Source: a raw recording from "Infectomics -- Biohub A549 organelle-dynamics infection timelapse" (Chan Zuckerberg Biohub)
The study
Live A549 human lung adenocarcinoma cells carrying fluorescent reporters are imaged in 3D over time on Mantis, a correlative label-free and light-sheet microscope, to follow organelles with and without flavivirus infection. With this marker the archive holds 45 dengue fields (five wells) and 9 uninfected control fields (one well).

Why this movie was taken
It is one field of that collection, not chosen for what it shows, and may be uneventful. Cells were given dengue virus at MOI 5. Left panel: fluorescence, green = SEC61B (endoplasmic reticulum), magenta = pAL40 (viral infection reporter). From general knowledge, not the record, such sensors are anchored in the endoplasmic reticulum and move into the nucleus once the viral protease cuts them. Right panel: label-free phase of the same field, one plane. 67 frames, 30 min apart, 3 to 36 h after infection (taking the archive's 'hours post perturbation' as the first frame); 0.227 µm per pixel. Fluorescence is a projection that may not span the full cell depth, shown with gamma 0.7 and fixed contrast; the brightest parts can saturate. Bleaching, drift and focus are not corrected.

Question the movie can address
Do the reporter's location and brightness, the endoplasmic reticulum and the cells' shape and number change over the recording, and if so when and in which cells?

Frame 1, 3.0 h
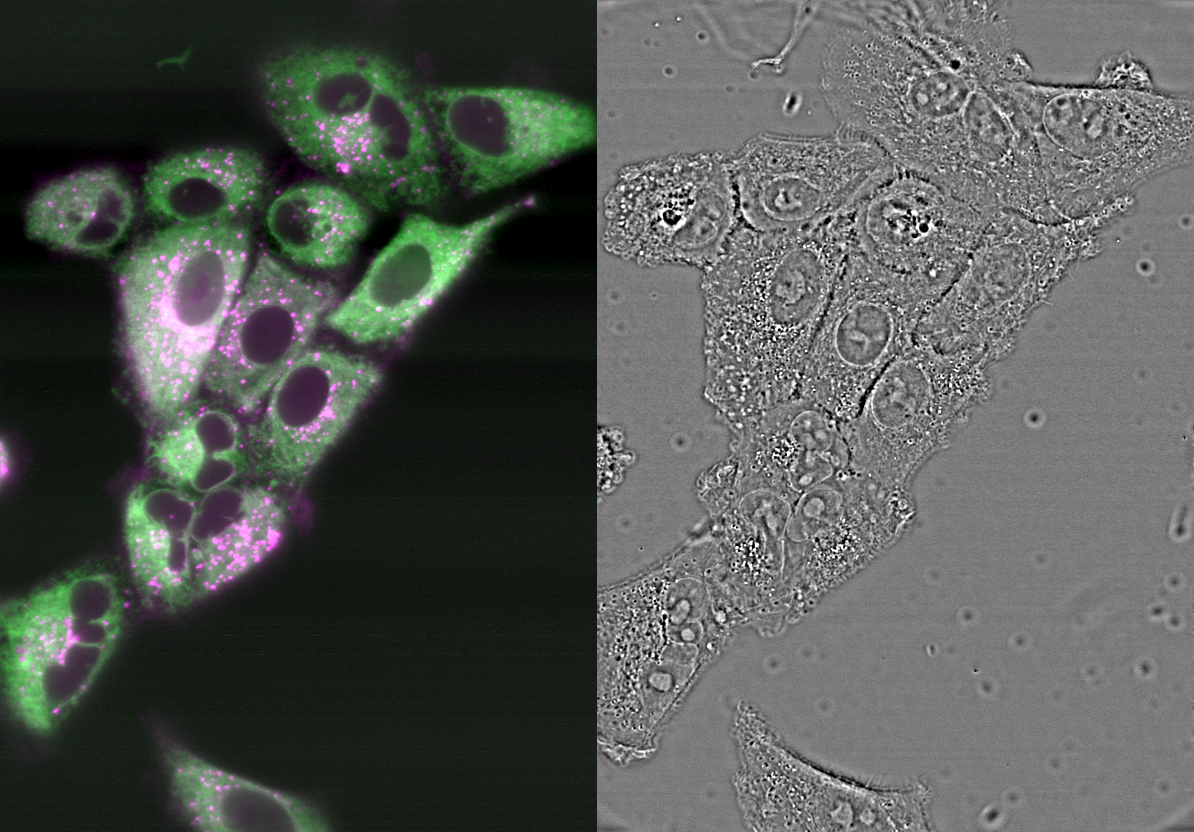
These A549 lung epithelial cells have probably taken up dengue virus by now but are not yet visibly remodelled by it. SEC61B, a subunit of the translocon through which ribosomes feed new proteins into the endoplasmic reticulum, fills the cytoplasm and rims each nucleus, so the ER looks continuous and nuclear envelopes appear intact. Dengue depends on this same membrane: from other work, its genome is translated there into one polyprotein, which host proteases and viral NS2B-NS3 cut, and replication then reshapes the ER into vesicles. If pAL40 is the usual ER-anchored sensor, protease activity should release it into the nucleus, making nuclear signal a readout of viral translation.

At 3 h nearly all nuclei are dark for pAL40, as expected before much protease accumulates. The reporter sits in cytoplasmic puncta, perhaps lysosomes or aggregates of the sensor, since their presence this early argues against replication sites. One elongated cell carries far more reporter and a faint nuclear haze; high expression or overlying cytoplasm in the projection could explain that as well as early cleavage. The cells form a flat, spread island with free borders, and phase shows clear nucleoli. Several cells have lobed or paired nuclei, common in this cancer line and so not evidence of infection.

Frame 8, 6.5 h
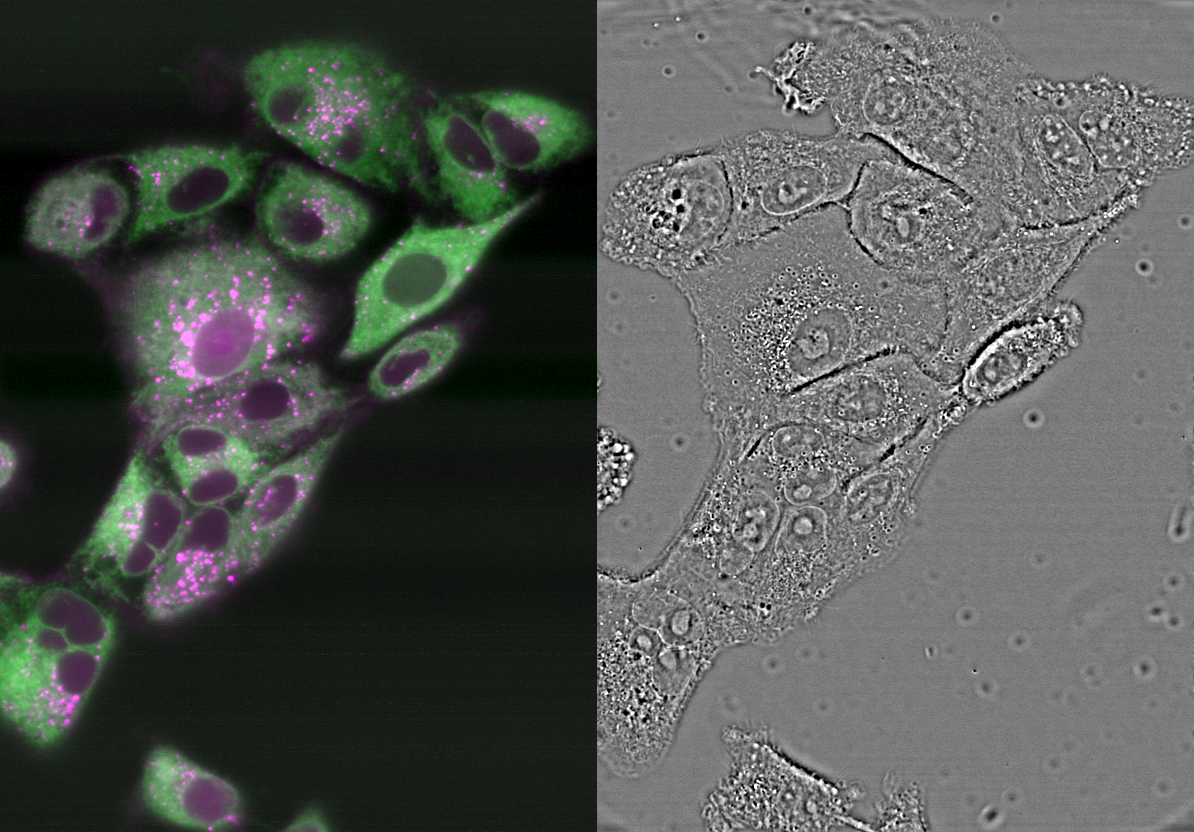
Three cells at the free borders divide, so infection has not yet stopped the cell cycle here. The first, at the right edge, has produced two compact daughters by 5.0 h. The second, at the upper right, rounds up at 5.5 h, losing its clear dark nucleus as SEC61B-marked ER reorganises through the cell, as expected when the nuclear envelope breaks down in mitosis. Its daughters separate by 6.0 h and have rimmed, ER-free nuclei again by 6.5 h. The lowest cell does the same in step: it rounds up on retraction fibres at 5.5 h, and by 6.0 h two smaller cells lie in its place, the nearer with a small round nucleus that already holds a weak pAL40 haze. Daughters inherit ER and some reporter puncta.

The reporter-rich cell spreads into a broad, thin sheet while its diffuse cytoplasmic signal falls and its nucleus comes to stand out in pAL40. Thinning should reduce overlying cytoplasmic haze, so this favours reporter inside the nucleus, perhaps early protease cleavage. Leaky sensor in a high expresser remains possible, since strongly expressing cells in uninfected fields also show a faint nuclear haze. Most other nuclei stay dark, so there is no island-wide response yet.

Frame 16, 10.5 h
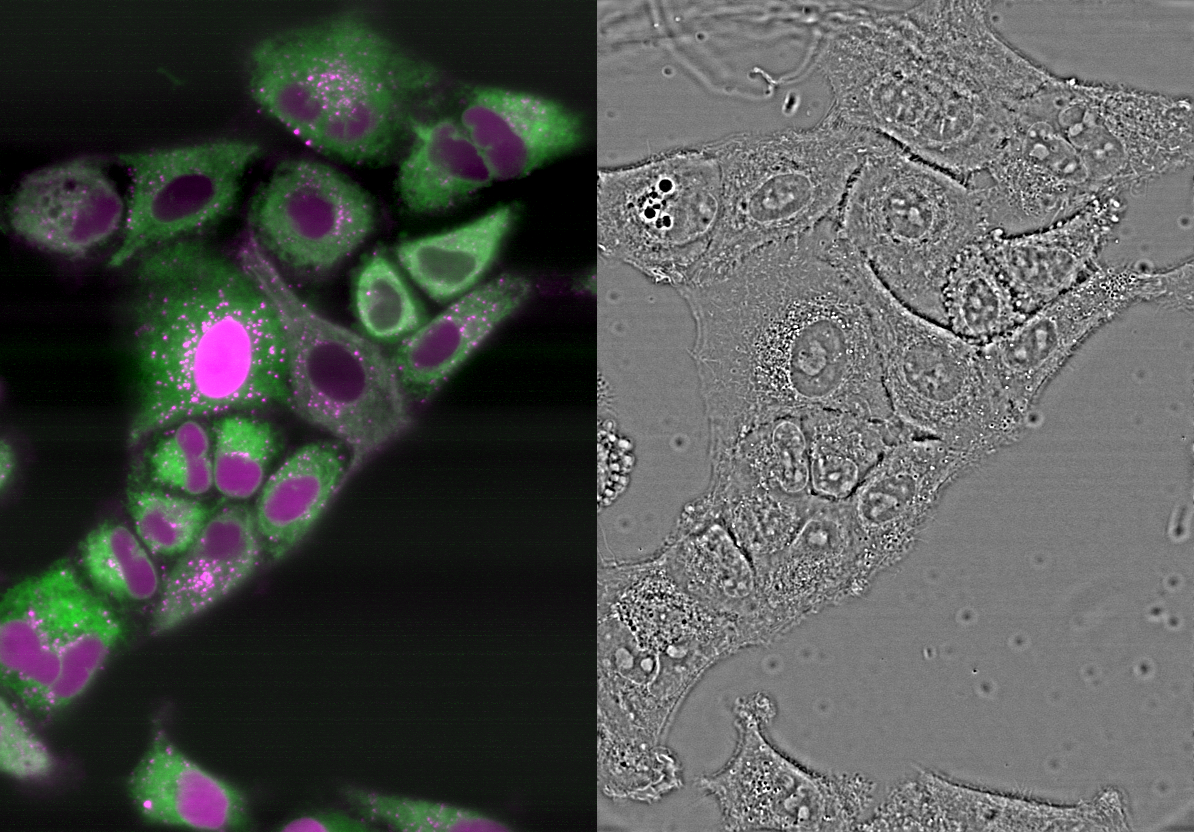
The reporter-rich cell now appears to be translating viral polyprotein fast enough for protease to cut much of its pAL40. Its nucleus brightens steadily from 7 h and is saturated by 10 h, while its diffuse cytoplasmic pAL40 drains away and leaves mainly SEC61B. This redistribution supports the earlier cleavage reading over simple leakiness or overlying haze, and its onset resembles the roughly 8 h seen with an ER-anchored dengue sensor in other cells (PMC9640912). Its right-hand neighbour keeps diffuse cytoplasmic reporter and a dark nucleus, so cells probably differ in when infection takes hold. Several nuclei in the lower island and the daughters at the lower edge also gain pAL40, more weakly. Nuclei in uninfected fields do not fill in this way, so early cleavage is likely there too.

The strongest SEC61B cell rounds up at 7.0 h and has two daughters by 8.0 h. They carry little pAL40, so their dark nuclei cannot rule out infection. Lower down, a paired-nucleus cell divides by 10.0 h and its neighbour, also with paired nuclei, by 10.5 h. Their daughters each receive one nucleus, but by 10.5 h one of these is hourglass-shaped and others are flattened against ER gathered on one side. No cell visibly dies.

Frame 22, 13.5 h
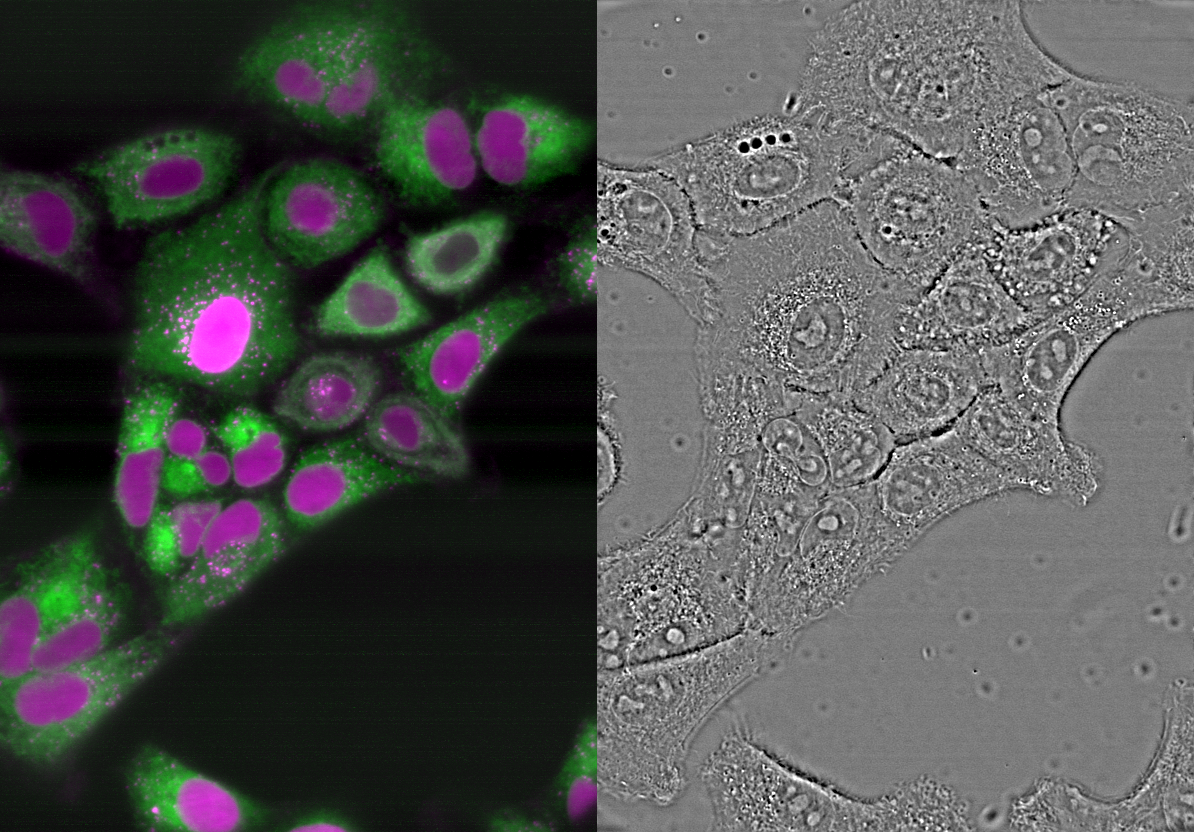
Viral protease activity now probably extends across much of the island, with different onset times. Between 10.5 and 13.5 h, the clearly pAL40-filled nuclei in view rise from about 11 to 18, including the upper-right pair, the right-edge cell and the lower cluster, while the earliest cell stays saturated. The strong-SEC61B daughters brighten only faintly. Uninfected fields show no such rise at any time, so general leak or accumulation is an unlikely cause.

The reporter-rich cell's dark-nucleus neighbour rounds up by 12.0 h, has two daughters by 12.5 h, and both respread by 13.5 h. Their nuclei now hold modest pAL40, while diffuse cytoplasmic reporter remains. Protease may have begun cutting there, although mitotic mixing or overlying puncta could contribute.

ER packs more densely beside the nuclei of the newborn lower cells and of the large multinucleate cell at lower left. The hourglass nucleus, already lobed soon after its mother's division, bends around its patch and looks like two bodies by 13.5 h, perhaps still joined out of view. Division of a two-nucleus mother, viral membrane remodelling or crowding could each contribute. Just above the reporter-rich cell, a spread cell shows one vacuole at 12.0 h and a row of four SEC61B-poor vacuoles at 13.5 h. No cell visibly dies.

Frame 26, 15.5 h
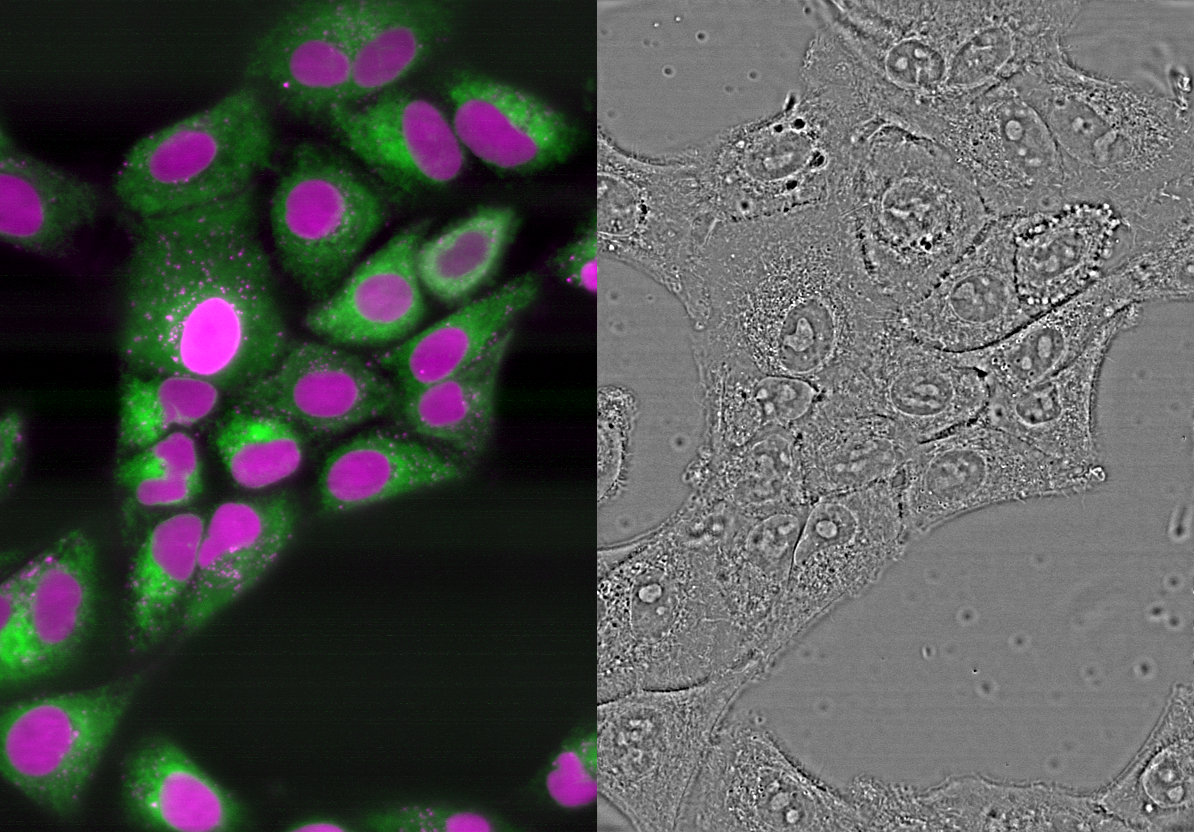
Viral protease probably now cuts pAL40 in cells that lagged earlier. The clearest case is the pair born at about 12.5 h: their nuclear pAL40 rises while the diffuse cytoplasmic reporter fades, leaving SEC61B and scattered puncta by 15.5 h. This loss alongside gain continues well after respreading, so cleavage explains it better than mitotic mixing or overlying puncta. Nuclei of the two cells above the reporter-rich cell also brighten steadily; because uninfected fields stay dark, leak alone is an unlikely cause.

The strong-SEC61B sisters now diverge: one spreads, loses much of its diffuse cytoplasmic reporter and gains nuclear signal; the other stays compact, with a dimmer nucleus and phase-bright granules along its edge. Unequal viral inheritance or different replication rates could separate them.

In the lower cluster, the two nuclear bodies prove to be one C-shaped nucleus curved around dense ER, supporting the suspected hidden connection. Neighbouring nuclei shift and fold as cells rearrange. The two cells above the reporter-rich cell carry small phase-dark vacuoles beside their nuclei by 15.5 h yet remain spread, so this limited swelling looks tolerated. ER patches persist, but no cell divides or visibly dies.

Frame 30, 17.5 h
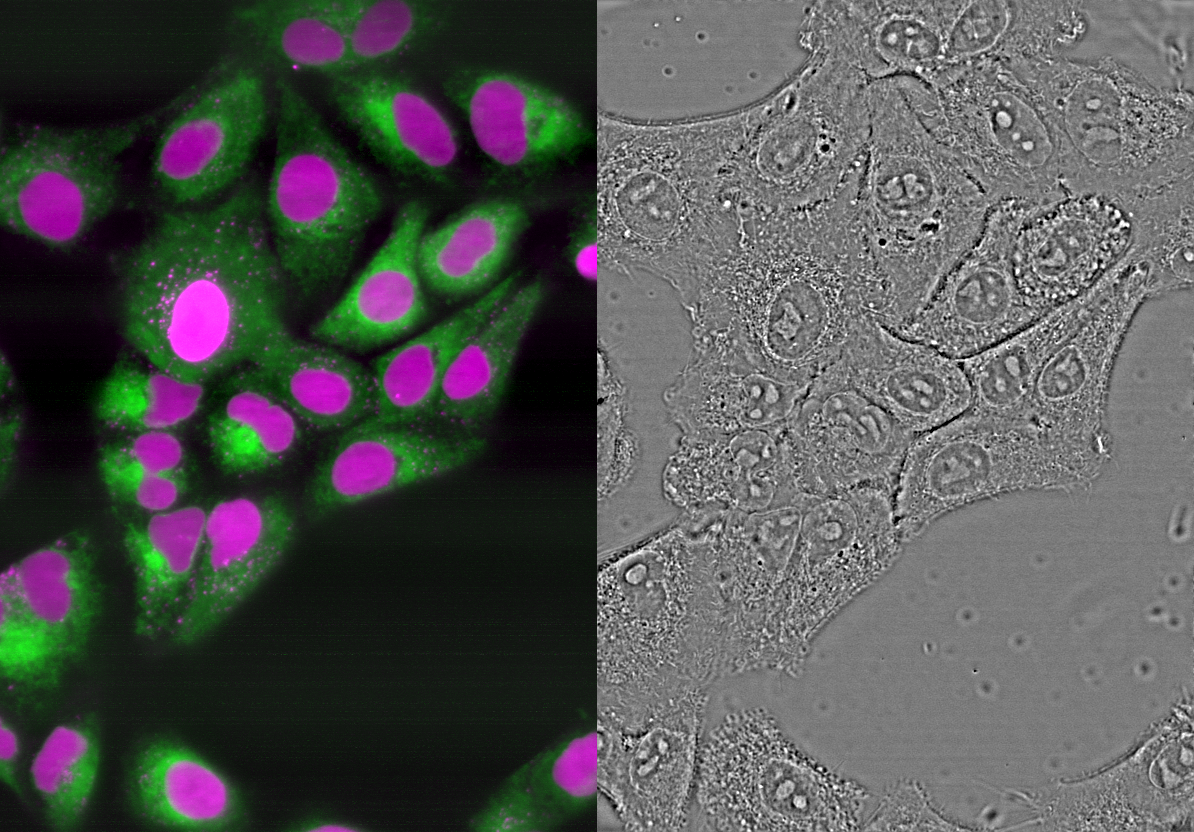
Cells with apparent viral protease activity can still divide. The lower-left cell already held clear nuclear pAL40; it rounds up at 16.0 h as the reporter spreads through its cytoplasm, and by 16.5 h two daughters have pAL40 concentrated in their nuclei again. That fits soluble, cleaved reporter escaping as the nuclear envelope opens, then being re-imported. It also means nuclear signal in daughters can be inherited rather than newly cut.

The compact strong-SEC61B sister is catching up: its hazy cytoplasmic pAL40 fades while its nucleus brightens, so delayed cleavage now fits better than lasting resistance. Its edge granules remain.

ER patches increasingly accompany nuclear deformation. In one central cell, the patch shifts around the nucleus, which goes from oval to kidney-shaped around it. The nearby C-shaped nucleus narrows into two lobes with a thin link, and an upper-right nucleus becomes indented beside its ER. Probably viral membranes or the centrosome-organised cytoskeleton press there, but neither is labelled. No cell visibly dies.

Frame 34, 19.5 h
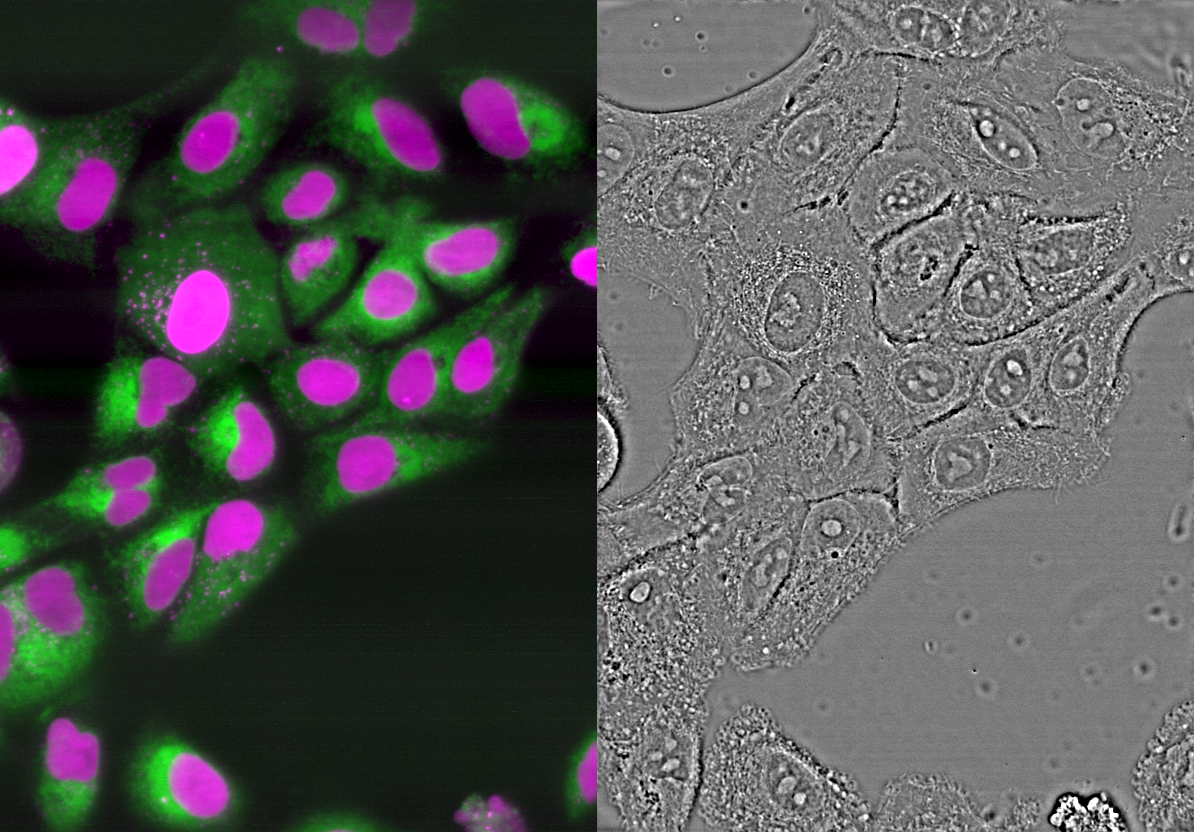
Cells with apparent viral protease activity keep dividing. The dark-at-first cell up and to the right of the reporter-rich cell, which by 18.0 h has strong nuclear pAL40, rounds up by 18.5 h. Its pAL40 spreads through the cell while SEC61B forms an irregular ring of ER. Two daughters exist by 19.0 h, with reporter refilling small nuclei that brighten and enlarge by 19.5 h. This repeats the pattern expected of soluble, re-imported reporter. A cell at the left edge is rounded with diffuse pAL40 at 19.5 h, so it may also be entering mitosis.

The compact strong-SEC61B sister flattens, loses most of its edge granules and gains nuclear pAL40. Those granules therefore accompanied a reversible contraction, not commitment to death.

ER patches and the nuclei curved around them turn together, suggesting mechanical coupling. One angular lower nucleus becomes oval, so deformation can relax.

The first death in view probably happens at the lower right edge. A partly visible cell there is still a flat sheet at 18.5 h; at 19.0 h the sheet is gone, and by 19.5 h a blebbed, phase-bright body with fragmented pAL40 and ER lies in its place. Apoptosis would fit, but part of the collapse is out of view. A neighbour with a saturated nucleus stays spread.

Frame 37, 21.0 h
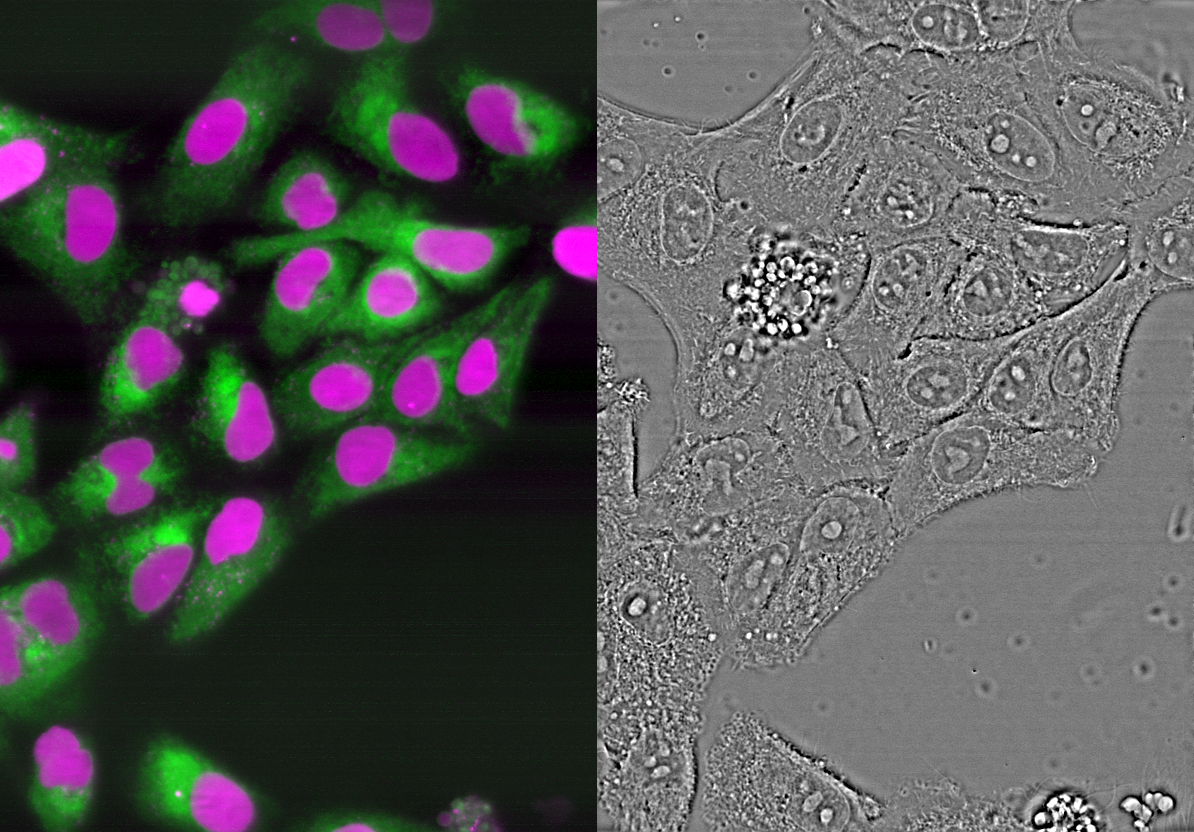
The reporter-rich cell, first to show strong nuclear pAL40, now dies, probably by apoptosis. It is still spread with a smooth oval nucleus at 20.0 h; by 20.5 h it has collapsed and blebbed, with a separate pAL40 body beside its shrinking nucleus. By 21.0 h it is a cluster of SEC61B-bearing vesicles around a small, compact pAL40 mass. Actomyosin contraction and caspase cleavage typically drive such disassembly, though neither is labelled. Death about 11 h after its nucleus saturated fits accumulated viral stress, but reporter overload or light damage could contribute.

Neighbours use the freed space: the formerly compact strong-SEC61B sister sends a broad ER-filled process toward it, and cytoplasm spreads around the remains. The C-shaped nucleus straightens as its ER patch shifts, and the heart-shaped nucleus beside the dying cell rounds, so deformation remains reversible.

At the lower right edge, the neighbour of the earlier dead cell blebs along its margin at 20.5 h. By 21.0 h it has pulled out of view, leaving retraction fibres and a small cluster of blebs with faint pAL40, probably another death. The rounded left-edge cell gives way to a small pAL40-positive nucleus, consistent with mitotic exit, but division is not clearly visible.

